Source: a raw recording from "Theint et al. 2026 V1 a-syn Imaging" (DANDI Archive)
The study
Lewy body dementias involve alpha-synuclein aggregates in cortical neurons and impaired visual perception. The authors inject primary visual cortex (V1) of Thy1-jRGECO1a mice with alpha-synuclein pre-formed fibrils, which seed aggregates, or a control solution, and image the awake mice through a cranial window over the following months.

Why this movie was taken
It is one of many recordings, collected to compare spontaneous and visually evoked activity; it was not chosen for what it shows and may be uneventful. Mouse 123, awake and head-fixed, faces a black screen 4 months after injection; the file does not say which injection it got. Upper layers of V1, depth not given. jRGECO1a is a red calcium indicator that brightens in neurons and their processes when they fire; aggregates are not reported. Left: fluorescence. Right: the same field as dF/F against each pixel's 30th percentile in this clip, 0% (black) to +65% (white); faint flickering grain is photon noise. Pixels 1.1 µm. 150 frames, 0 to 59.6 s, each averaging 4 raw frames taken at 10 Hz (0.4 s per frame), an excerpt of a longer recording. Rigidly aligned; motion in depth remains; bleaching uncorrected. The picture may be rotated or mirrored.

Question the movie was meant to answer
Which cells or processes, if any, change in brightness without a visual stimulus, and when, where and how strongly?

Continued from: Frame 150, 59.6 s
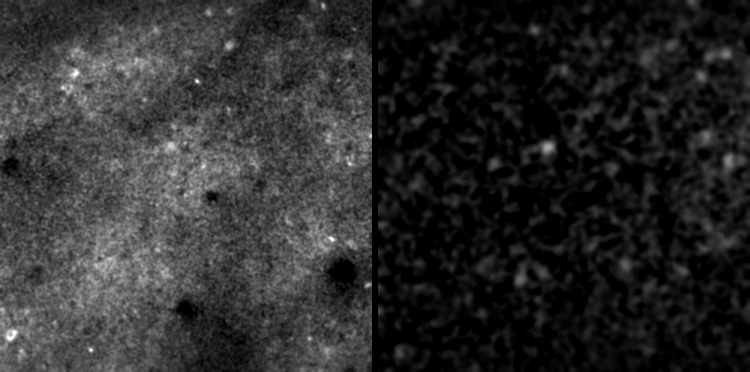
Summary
Excitatory neurons in upper-layer V1 fire spontaneously when recurrent, neuromodulatory and arousal-related inputs bring them to threshold. Spikes admit calcium, jRGECO1a brightens, and the signal halves within 0.2 s once spiking stops (110 to 180 ms in Thy1-jRGECO1a mice, PMC6181368).

In this awake mouse, a few neurons at a time burst briefly over a quiet majority. The corner neuron was active at 0.0 s, an upper neuron at 0.8 to 1.2 s, and the same two together at 12.0 to 12.8 s. Vessel-side neurons fired in turn at 2.0 to 4.0 s, and one built up until 6.0 s. Upper-left neighbours were repeatedly active, notably at 23.6 to 26.4, 30.4 to 30.8 and 41.6 to 42.4 s. Two somata beside the central gap brightened together at 15.2, 27.2, 38.8 to 39.2 and 57.6 to 58.0 s, the farther one bursting for up to about 1.5 s.

Near-silent moments intervened, as at 9.2, 20.4 to 20.8, 38.0 and 42.8 to 43.2 s. Neuropil swung by up to about 16% of its mean, often within one 0.4 s frame and sometimes on one side only, while compact bright spots in the same tissue did not follow it. Calcium in axons and dendrites therefore explains most of these swings better than motion in depth. Small depth shifts still occur, with a slow drift between about 41 and 46 s.

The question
The movie answers this largely for somata and partly for neuropil. Individual somata clearly brighten without a stimulus, many saturating the +65% scale, usually for 0.4 to 1.5 s and at scattered sites. The best evidence is the corner neuron at 0.0 s, the corner and upper neurons at 12.4 s, the upper-left pair at 41.6 to 42.4 s, and the gap pair at 27.2, 38.8 and 57.6 to 58.4 s.

Weak single-frame rises, such as the spots at 40.8 s, may be a few spikes or refocusing, and some cells first seen after 44 s may have drifted into focus. Possible dendrites appear only as faint streaks. Neuropil changes are probably neural, but running and pupil size are not available here, so their drive is unknown, and uncorrected bleaching may add to the slightly brighter start. One mouse of unknown injection, with no stimulus epoch, says nothing about fibril effects or evoked activity.

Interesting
1. The two gap somata, about 55 µm apart, follow each other closely (correlation 0.83, against at most 0.22 when one trace is shifted in time), and a soma below the large vessel joins three of their bursts. They may belong to a small ensemble, as described for spontaneous activity in mouse visual cortex (PMC8376248). Confidence is moderate: the joint firing is clear, but events are few and shared input is inferred. Test with longer, multi-plane recordings, shuffled correlations, and tracking of running and pupil size.

2. Strong bursts occur while neuropil is near its floor (6.0, 27.2 to 27.6, 42.0, 57.6 to 58.4 s). Local or intrinsic drive could recruit single cells without widespread input. Confidence is low to moderate, because the cause of the lulls is not measured. Test with an added calcium-independent fluorophore to exclude motion, and with recordings of membrane potential.

3. The high-resting neuron and several small spots stay bright in raw fluorescence through the clip without transients, even when cells touching that neuron fire. The neuron may have high expression or raised calcium; the spots may be sensor in lysosomes, where jRGECO1a is known to accumulate in these mice (PMC6181368), or lipofuscin. Their persistence is certain, their identity a guess. Test with spectral imaging, then histology for lysosomal markers and phosphorylated alpha-synuclein.

